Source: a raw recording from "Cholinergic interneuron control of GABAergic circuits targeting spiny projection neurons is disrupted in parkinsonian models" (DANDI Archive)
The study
Cholinergic interneurons release acetylcholine in the striatum, where it acts on GABAergic interneurons that regulate spiny projection neurons. The authors compare this circuit in control mice and Parkinson's disease models.

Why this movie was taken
It is one of many repeated trials, made to measure electrically evoked acetylcholine release in control and model mice; it was not chosen for what it shows. This one is from a Parkinson's model mouse (male C57BL/6; keywords list dopamine depletion), mouse 2, slice 1, field 6, trial 2. A live 280 µm sagittal slice is imaged by two-photon. GRAB-ACh3.0, a membrane sensor, brightens when it binds extracellular acetylcholine. Left: fluorescence, fixed contrast. Right: dF/F against the 3 s before the pulse, black -20% to white +150%, more heavily smoothed, dim pixels damped. The field is a disc 50 µm across, 0.13 µm per displayed pixel; black corners and central dot are unscanned. There are 165 frames over 8.425 s, about 51 ms apart. One electrical pulse is logged at 4.95 s, from a bipolar electrode outside the field. Smoothing over 3 frames blurs onset timing; fine flicker is photon noise; motion and bleaching are uncorrected. No structures are labelled.

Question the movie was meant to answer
Does extracellular acetylcholine signal change after one pulse and, if so, when, where, how much and for how long?

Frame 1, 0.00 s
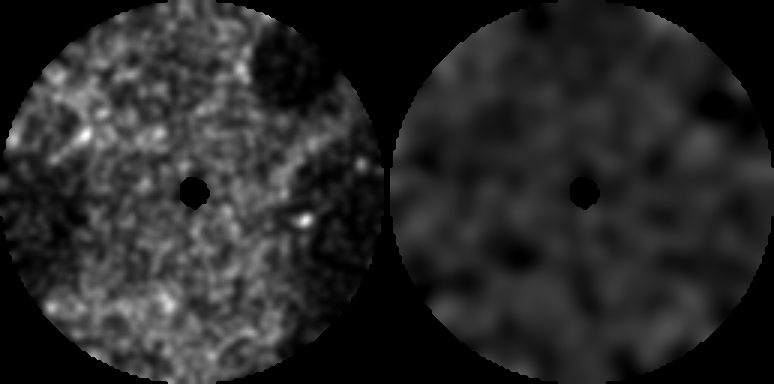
The striatal neuropil here is at rest, about five seconds before the pulse, with extracellular acetylcholine near its baseline. The sensor sits in the membranes of fine dendrites, axons and possibly glia, so these packed processes give a dense, granular mesh across most of the field. A sharply rounded gap about 12 µm wide is probably an unlabelled cell body, perhaps a spiny projection neuron. The two broader dim areas at opposite edges could be more somata or the myelinated axon bundles that cross the striatum, and the few bright spots may be membrane-rich processes or sensor aggregates.

Striatal acetylcholine comes mainly from cholinergic interneurons, which are sparse but have very dense axonal arbors. In other work they fire spontaneously in slices, and acetylcholinesterase and diffusion clear what they release within a fraction of a second. Baseline fluorescence may therefore include some tonic acetylcholine, though unbound sensor also glows. The pulse should excite these axons directly and test how much they release in this Parkinson's model, where dopamine loss probably removes D2-receptor braking.

For now dF/F averages about 5% above its reference period. An excess this small could be sensor that has not yet bleached or slightly more tonic acetylcholine. Its patches look like noise, and no local release site stands out.

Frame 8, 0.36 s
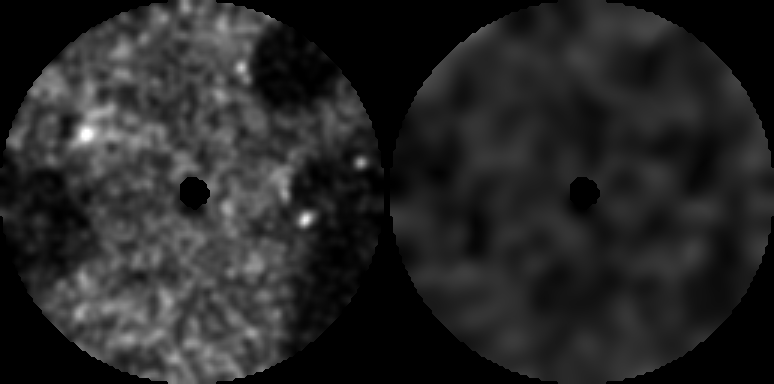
The resting neuropil barely changed over this third of a second: extracellular acetylcholine shows no abrupt field-wide rise or fall and no lasting local hot spot. The dF/F patches shift or fade within a few frames, as photon noise would. The brightest spots stay in place without a lasting dF/F rise, so they are more likely fixed, sensor-rich membranes or aggregates than sites of release.

The average is still about 4% above the reference period, which starts about 1.6 s later, and it has begun to slip by about a point. Slow sensor bleaching explains this best, since other recordings from this study, control and model alike, begin with the same dimming; a small fall in tonic acetylcholine would look similar. This does not mean the cholinergic axons are silent. Interneurons firing out of step could release small amounts that are cleared before they build up, leaving signals below this noise. What the frames argue against is a large, synchronous spontaneous release during this interval.

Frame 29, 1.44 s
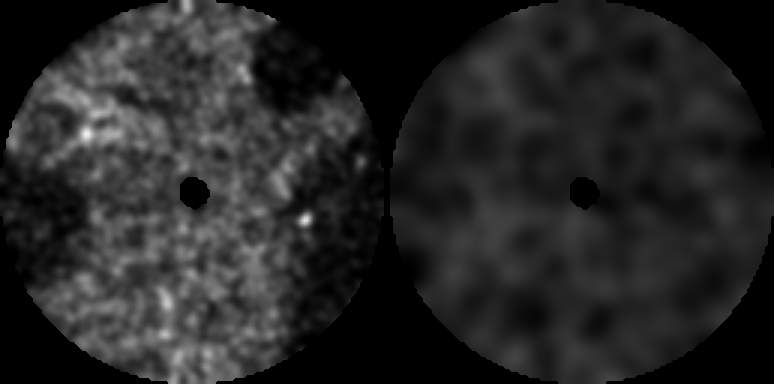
The neuropil stayed at rest for another 1.1 s, with no release-like change in extracellular acetylcholine. Average dF/F drifts gently down from about 4% to about 2.5%, too slowly and evenly for a release event and most simply slow bleaching. Faint patches form and dissolve in different places without recurring at one site or spreading outward, so they still look like photon noise.

This longer window adds some weight to the earlier reading. Cholinergic interneurons in other slices typically fire about 3-10 spikes per second (PMC8878708), so axons supplying this field could well have fired during it. If they did, their release was probably too small, too local or too poorly synchronised to rise above the noise; silent or severed axons would look the same. The rounded soma-like gap and the fixed bright spots keep their positions, so tissue drift is unlikely to be hiding a sizeable response.

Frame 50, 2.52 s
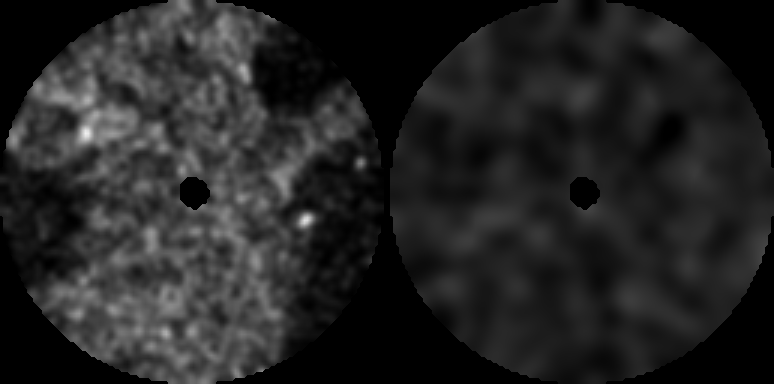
The neuropil remained at rest, and extracellular acetylcholine shows no release-like change over this further 1.1 s. GRAB-ACh3.0 signals take a few tenths of a second to fade in other recordings from this study, so a sizeable release event should leave a glow that lingers in one place and fades gradually. Here a dF/F patch is forgotten within about 0.15 s, no longer than the three-frame smoothing alone would hold it, which suits photon noise better than acetylcholine binding and unbinding.

Average dF/F slips from about 2.5% to zero and flattens. From 1.95 s the frames fall inside the dF/F reference period, so an average near zero is now partly built in. The membrane mesh itself loses the same 2% or so, so the sensor is settling after early bleaching, or less probably after a slight fall in tonic acetylcholine. Any spontaneous firing by cholinergic axons here still leaves no resolvable trace, and nothing visible suggests a synchronous release that would contaminate the baseline for the coming pulse.

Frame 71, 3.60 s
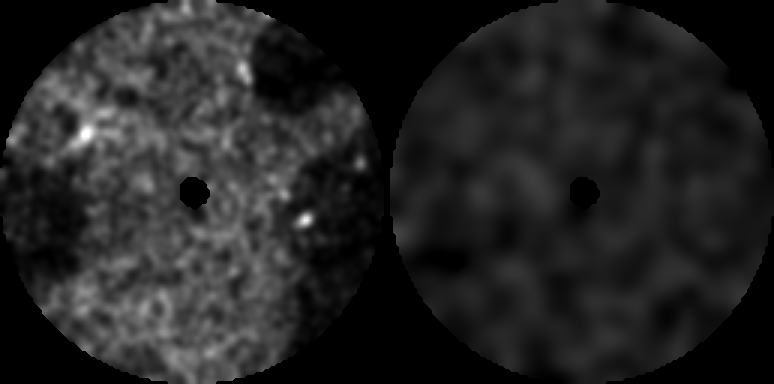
The neuropil is still at rest, and extracellular acetylcholine shows no detectable change over this further 1.1 s. Faint dF/F patches, including one beside the unscanned centre at 3.24 s and an arc near it at 3.60 s, are absent from the neighbouring times shown. Sizeable release should leave bound sensor glowing longer than that, so photon noise remains the better explanation.

The sensor-bearing membranes now hold their brightness to within about 1%, so the early dimming has slowed and bleaching should do little to a response lasting a second. A later fall in signal would then be easier to attribute to acetylcholine clearance. This interval lies wholly within the dF/F reference period, so it cannot independently establish the absolute level of tonic acetylcholine. It also cannot show how rested the cholinergic terminals are: asynchronous release too small to see here could still have drawn on their vesicles before the pulse, now about 1.35 s away.

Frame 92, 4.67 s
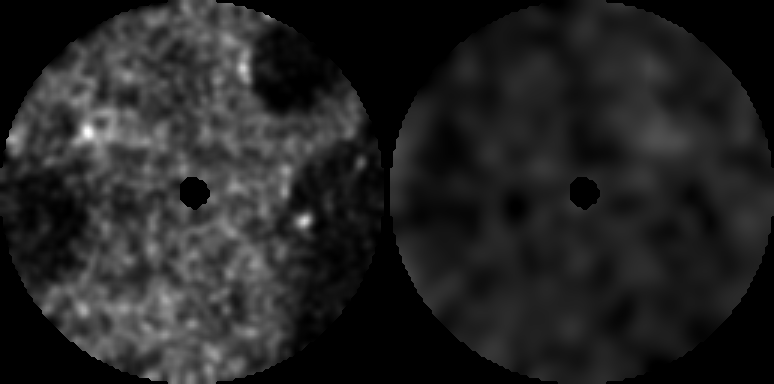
The neuropil remains at rest to within about 0.3 s of the pulse, with no field-wide or sustained change in extracellular acetylcholine. A dF/F patch beside the unscanned centre at 4.52 s has faded by 4.67 s, sooner than this sensor would be expected to release bound acetylcholine. At 4.67 s a faint, broader patch lies in the sensor-bearing neuropil just below the soma-like gap. It precedes the pulse by more than the frame smoothing can blur, so it cannot be evoked. A small spontaneous release there is possible, but the patch is barely above the flicker and only its persistence would support that.

The membrane mesh and its fixed bright spots keep their brightness and position, so the tissue enters stimulation from a stable baseline. With no synchronous release visible just beforehand, a prompt, lasting rise after 4.95 s would most simply reflect the pulse driving cholinergic axons, directly or through their excitatory inputs.

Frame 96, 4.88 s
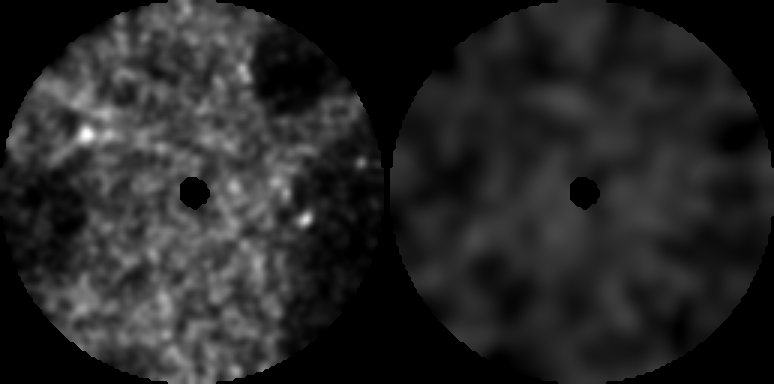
The neuropil stayed near rest through 4.83 s, and then dF/F rose slightly and broadly across the sensor-bearing membranes in the middle of the field at 4.88 s. Unlike the earlier isolated patches, this faint lift covers much of the neuropil around the unscanned centre. It is nominally before the pulse, but the three-frame smoothing can draw in signal from the next frame, whose scan may extend past 4.95 s. The lift could therefore be the leading edge of evoked acetylcholine release, or just a slightly larger fluctuation. Only its growth or loss in the next frames can decide, and it does not show that cholinergic axons released before being stimulated.

The patch below the soma-like gap at 4.67 s had largely gone by 4.73 s. Bound sensor should have let go more slowly, so that patch was probably noise, not spontaneous release. The membrane mesh and bright spots otherwise remain steady.

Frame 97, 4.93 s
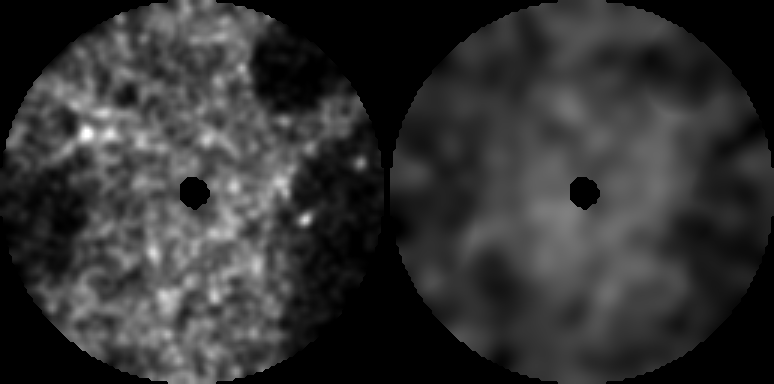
Acetylcholine is now very probably building up in the neuropil, because the lift at 4.88 s has grown and widened instead of fading as the earlier patches did. In the sensor-bearing membranes around the unscanned centre, dF/F has climbed from roughly 11% to about 39%. This supports the 4.88 s lift as the leading edge of the evoked response; its nominal lead over the pulse fits frame smoothing and scan time, not spontaneous release.

The rise looks centre-first, because outer neuropil has reached only about 13%. This is probably not acetylcholine spreading outward: the same concentric lead appears in other mice of this study, as expected if each scan reaches the centre last and the pulse falls within one scan. Once that lag is allowed for, release looks near-synchronous across tens of micrometres. That suits many sites along the dense cholinergic axons, with acetylcholine diffusing over the short gaps between them, although smoothing would hide a fast wave or individual hot spots. The soma-like gap and the dim edge regions hardly change, as expected where sensor is sparse and dF/F is damped, so their weak signal does not show less acetylcholine there. A small tissue shift could not produce so broad a rise.

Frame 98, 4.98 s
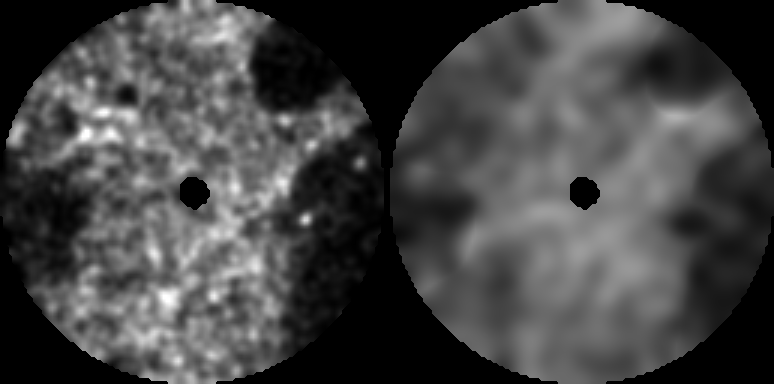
Extracellular acetylcholine continues to build up through the neuropil, and GRAB-ACh3.0 is still filling with it. In the sensor-bearing membranes around the unscanned centre, dF/F has risen from about 39% to roughly 60%, and the membrane mesh is now visibly brighter in the fluorescence itself. This growth makes evoked release the clear reading. Cholinergic axons probably release most of it within milliseconds, so the slower climb likely reflects sensor binding, diffusion and frame smoothing, with clearance not yet dominating.

Outer neuropil has reached about 40%, still behind the centre as scan order would leave it. The neuropil rim bordering the soma-like gap is brightest, near 95% at its peak and about 70% along its length, perhaps from nearby release sites or responsive membrane, but one frame cannot establish a hot spot. By contrast, the fixed bright spot in the dim area near the unscanned centre barely brightens and sits in a dF/F low, so it is more likely autofluorescent material or unresponsive sensor aggregate than functional sensor-rich membrane.

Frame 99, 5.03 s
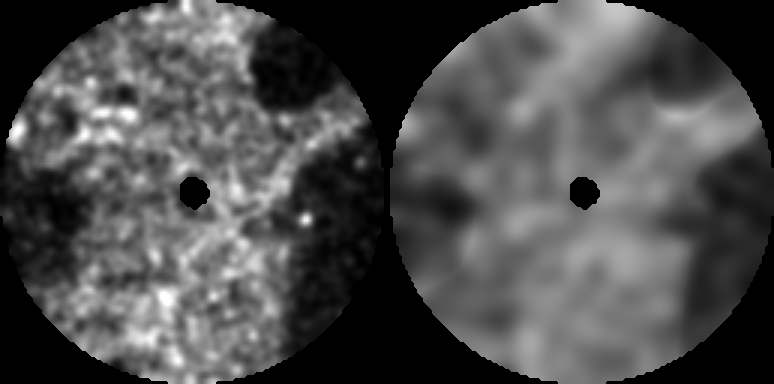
Extracellular acetylcholine is now close to its peak as the sensor reports it. In the neuropil around the unscanned centre, dF/F stays just above 60%, after gaining nearly 30 and then about 20 points in the two preceding frames. The outer neuropil still climbs, from about 40% to 55%, which probably reflects its earlier place in each scan more than later release. The single release episode has probably finished, with GRAB-ACh3.0 binding now roughly balanced by unbinding as acetylcholinesterase and diffusion remove transmitter. Free acetylcholine may already be falling, because this sensor lags it. Saturation could also flatten the rise, but the same sensor exceeds 100% in other recordings from this study, which makes that less likely.

The neuropil rim below the soma-like gap, near 80% along its length, remains among the stronger areas, modestly favouring a real local difference, although neighbouring smoothed frames share data. Neuropil at the field's upper margin now responds as strongly, so the rim is not the only such place.

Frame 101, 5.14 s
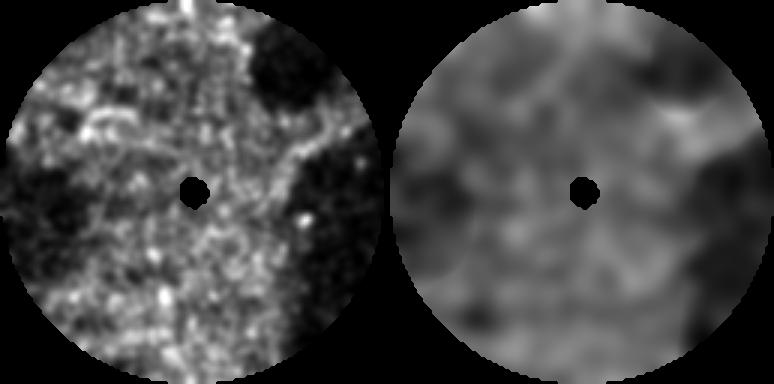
Acetylcholine removal now outweighs new release, and the neuropil has passed its peak as the sensor reports it. Around the unscanned centre, dF/F has slipped from about 62% to 54% at 5.09 s and 47% at 5.14 s. The loss is a few times slower per frame than the rise, fitting brief release followed by clearance. In other striatal slices, inhibiting acetylcholinesterase prolongs this sensor's response to one pulse without a clear change in its peak (PMC13449880), so the fall probably reflects transmitter breakdown together with GRAB-ACh3.0 letting go. Bleaching is far too slow, given the nearly steady baseline beforehand.

The decline spreads over most of the neuropil without a retreating edge, suggesting local removal throughout instead of drainage toward one side. The rim below the soma-like gap still holds roughly 70%. Because 4.98 and 5.14 s share no smoothed frames, its persistence strengthens the case for a real local difference. The tissue has shifted by about 0.1 µm, perhaps twice that beside the gap, but this would add only a few points to the rim's excess of about 25. Denser release sites or a larger responsive share of the local fluorescence could each explain it; slower clearance would show later.

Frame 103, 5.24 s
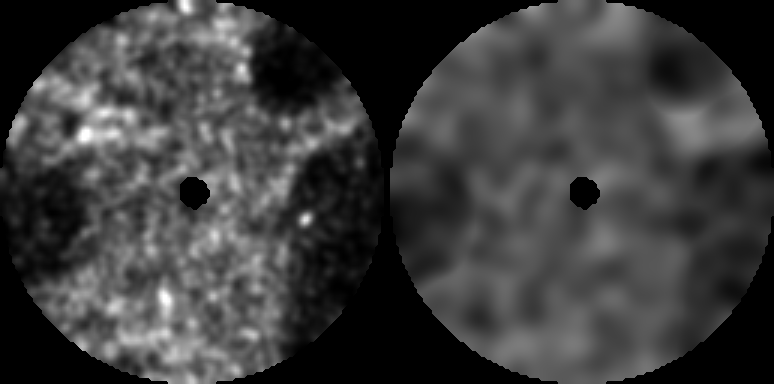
Acetylcholine clearance continues across the neuropil, and the sensor has now lost nearly half its peak response. In the membranes around the unscanned centre, dF/F has fallen from about 47% to 34%, about 0.2 s after the peak near 62%, and the membrane mesh is dimmer. With no second rise, these frames give no sign of prolonged or recurrent release large enough to offset clearance. Acetylcholinesterase probably sets the pace together with diffusion and GRAB-ACh3.0 unbinding, so free acetylcholine may have dropped faster than this.

The fall is similar near the centre and in the outer neuropil, so removal looks local everywhere.

The rim below the soma-like gap is also falling, but at roughly 54% it stays about one and a half times its surroundings, much as before. Its decline in step with them points to a larger local response or a more responsive share of the local fluorescence more than to failed clearance.

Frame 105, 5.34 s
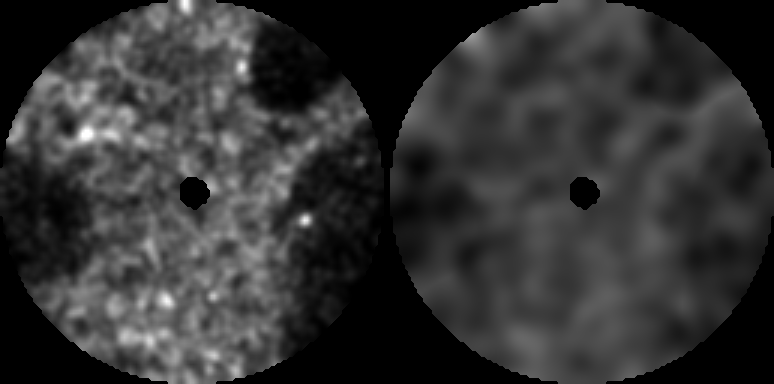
Acetylcholine clearance continues throughout the neuropil, and GRAB-ACh3.0 is returning toward its unbound state. In the membranes around the unscanned centre, dF/F has fallen from about 34% to 22%, about a third of the peak, but still above the pre-pulse level. The fall since the peak is close to a simple exponential with a time constant near 0.3 s. That suits one brief release followed by breakdown, diffusion and sensor unbinding. The same sensor fades with a time constant nearer 0.2 s in some other recordings from this study, so unbinding alone probably does not set the pace here, and some free acetylcholine may remain. No second rise suggests renewed release.

The rim below the soma-like gap has dropped from about 54% to 24%, nearly matching its surroundings. Had it kept its earlier proportion it would be near 30%, and the shortfall is about the size of this strip's usual flicker. These frames therefore argue against slow local clearance, but they do not show that the rim clears faster.

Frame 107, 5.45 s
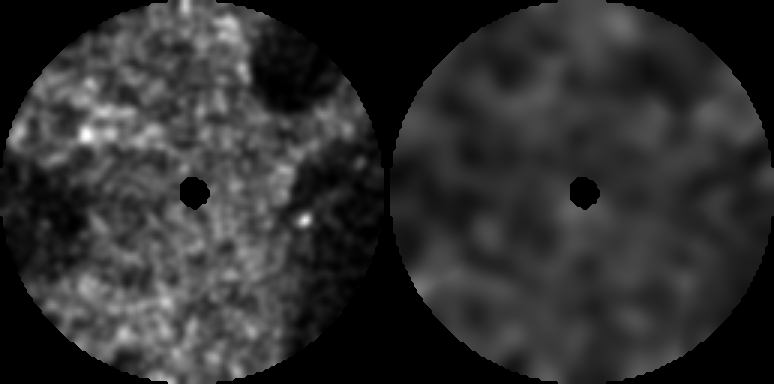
Acetylcholine clearance is in its late phase, with GRAB-ACh3.0 still easing toward baseline. Around the unscanned centre, dF/F has slipped from about 22% to 15%, and the membrane mesh dims slightly. This step fits the earlier time constant near 0.3 s, with no sign of a slower second phase. Most free transmitter has probably been broken down by acetylcholinesterase or has diffused away already, so the remaining signal is probably shared between sensor unbinding and a little residual acetylcholine. The fixed bright spot in the dim area stays bright while the mesh fades, again as autofluorescence or unresponsive aggregate would.

The residual response is now close to the noise. A patch just below the unscanned centre persists from 5.39 to 5.45 s, but those frames share smoothed data, so it is not evidence of renewed release. The rim below the soma-like gap holds about 24% against 16% in the neuropil as a whole, so it is again somewhat brighter than its surroundings; the near match at 5.34 s was probably flicker on a response that fades nearly in parallel. Nothing yet shows a dip below the resting level, as a pause in tonic release might produce.

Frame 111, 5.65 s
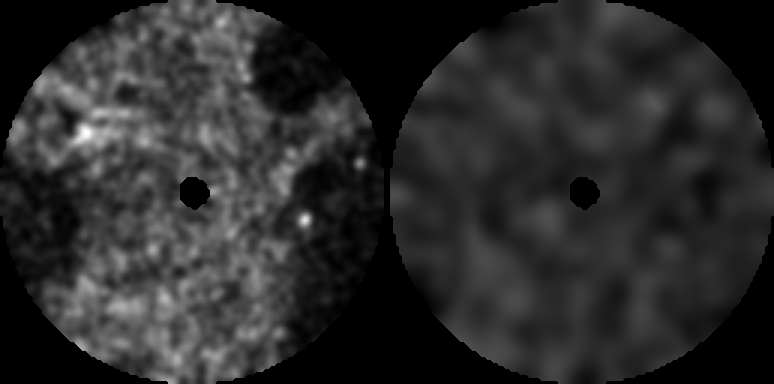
Acetylcholine signalling in the neuropil is nearly back to rest, about 0.7 s after the pulse. Dataset-wide flicker aside, dF/F has eased from about 15% to roughly 10%, close to what the time constant near 0.3 s predicts. A brief levelling near 13% from 5.50 to 5.60 s stands only about 2 points above that curve, no more than the drifts seen at rest. The sensor is therefore still following a single decay, with no slow tail that would suggest continuing release or impaired breakdown by acetylcholinesterase.

One patch at the field's margin, beside a dim area, peaks at 5.50 s and is gone by 5.60 s. It is twice as strong at 5.50 s as in the frames on either side, exactly the shape that smoothing gives one noisy frame, so it is not evidence for local release. The average stays slightly above the pre-pulse level, and no field-wide undershoot has appeared. Any pause in cholinergic interneuron firing after the pulse therefore remains undetectable here, partly because the decaying response would mask it.

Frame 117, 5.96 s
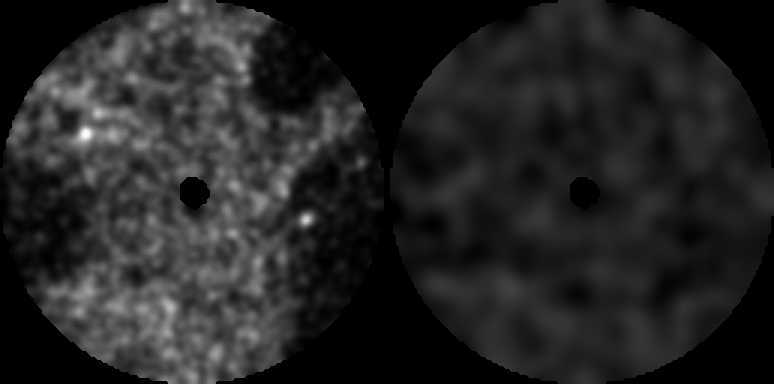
Acetylcholine signalling in the neuropil has returned to about its resting level by roughly 1 s after the pulse. dF/F eases from about 10% to within a few percent of zero, with most of the fall by 5.86 s and little change afterwards. A time constant near 0.3 s would leave about 3%, which this noise cannot distinguish from full recovery. GRAB-ACh3.0 has therefore probably released nearly all its evoked acetylcholine, and breakdown by acetylcholinesterase shows no sign of a slow component in this dopamine-depletion model, although one trial without a control cannot show whether clearance is normal.

The darker dF/F patches change place from frame to frame, so they do not establish an undershoot or a pause in cholinergic firing. A small spot in the dim area near the field's margin looks fainter, but within its usual flicker. The shift of about 0.1 µm that followed the pulse has largely reversed, so tissue position adds little to the recovered baseline.

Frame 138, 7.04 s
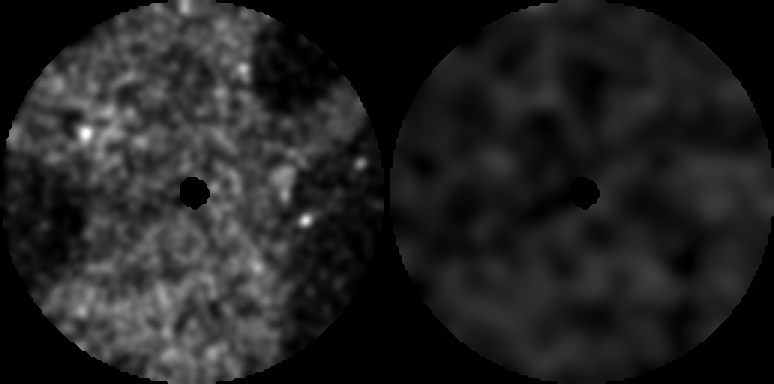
The neuropil has settled back to rest: from 1 to 2.1 s after the pulse, extracellular acetylcholine shows no further release-like change. dF/F stays within a few percent of zero, and its lighter and darker patches keep changing place. The paler patch over the dim area beside the unscanned centre at 7.04 s is not evident at 6.88 s and lies where sensor is sparse, so it is probably noise.

With the evoked signal gone, this is a cleaner test for later effects. Cholinergic axons show no delayed synchronous release. The average slips by only about a point, at the pace of slow bleaching, so there is no clear undershoot. A pause in their firing may have ended earlier, while the decay still masked it, or tonic acetylcholine may be too low for its loss to show. Recovery almost to the pre-pulse level shows that the pulse caused no lasting sensor loss.

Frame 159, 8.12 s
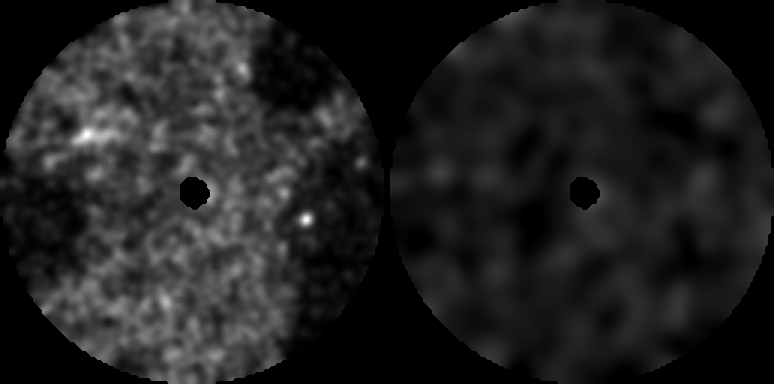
The neuropil stayed at rest from about 2.1 to 3.2 s after the pulse, with no release-like change in extracellular acetylcholine. Average dF/F eases from about 1% to about 2% below zero, a slow sag that bleaching explains more simply than a fall in tonic acetylcholine. Faint patches, such as those beside the unscanned centre at 7.60 and 8.12 s, do not persist between the times shown. Cholinergic axons therefore show no late synchronous release, and any resumed tonic firing stays below the noise, as before the pulse.

Across the trial, one pulse evoked a single, nearly field-wide acetylcholine transient: roughly 60% dF/F at its peak within about 0.1 s, half gone about 0.25 s later, and back near baseline by 1 s. Brief release from many axonal sites, followed by transmitter breakdown, diffusion and sensor unbinding, explains this best. The slices' cholinergic axons thus remain releasable in this Parkinson's model, but whether release or clearance is altered needs matched control mice and repeated trials.

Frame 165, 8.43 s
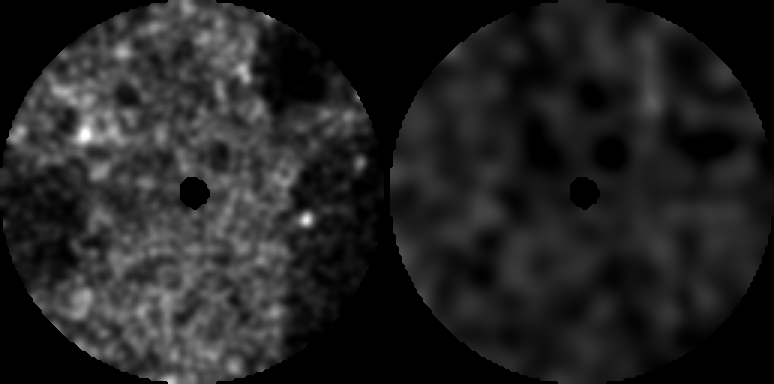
The neuropil stayed at rest to the end of the recording, about 3.5 s after the pulse, with no release-like change in extracellular acetylcholine. Average dF/F ends about 2% below zero, continuing the slow sag. The coarser light and dark patches at 8.43 s, including small dark spots near the unscanned centre, probably reflect less averaging in the last frame, which has no later neighbour to smooth with, so they are not evidence of a dip in tonic acetylcholine.

A narrow strip of membrane beside the soma-like gap brightens steadily from about 8.17 to 8.43 s, by roughly 25 points, longer than the smoothing alone would link. A small local release is possible, but it climbs far more slowly than the evoked response, and the strip lies on a steep sensor edge where a shift of about 0.1 µm could account for part of the rise and noise for some more. The recording ends before its persistence can be tested. The cholinergic axons thus show one clear, synchronous release in this trial, the evoked one; asynchronous tonic release remains unresolved.

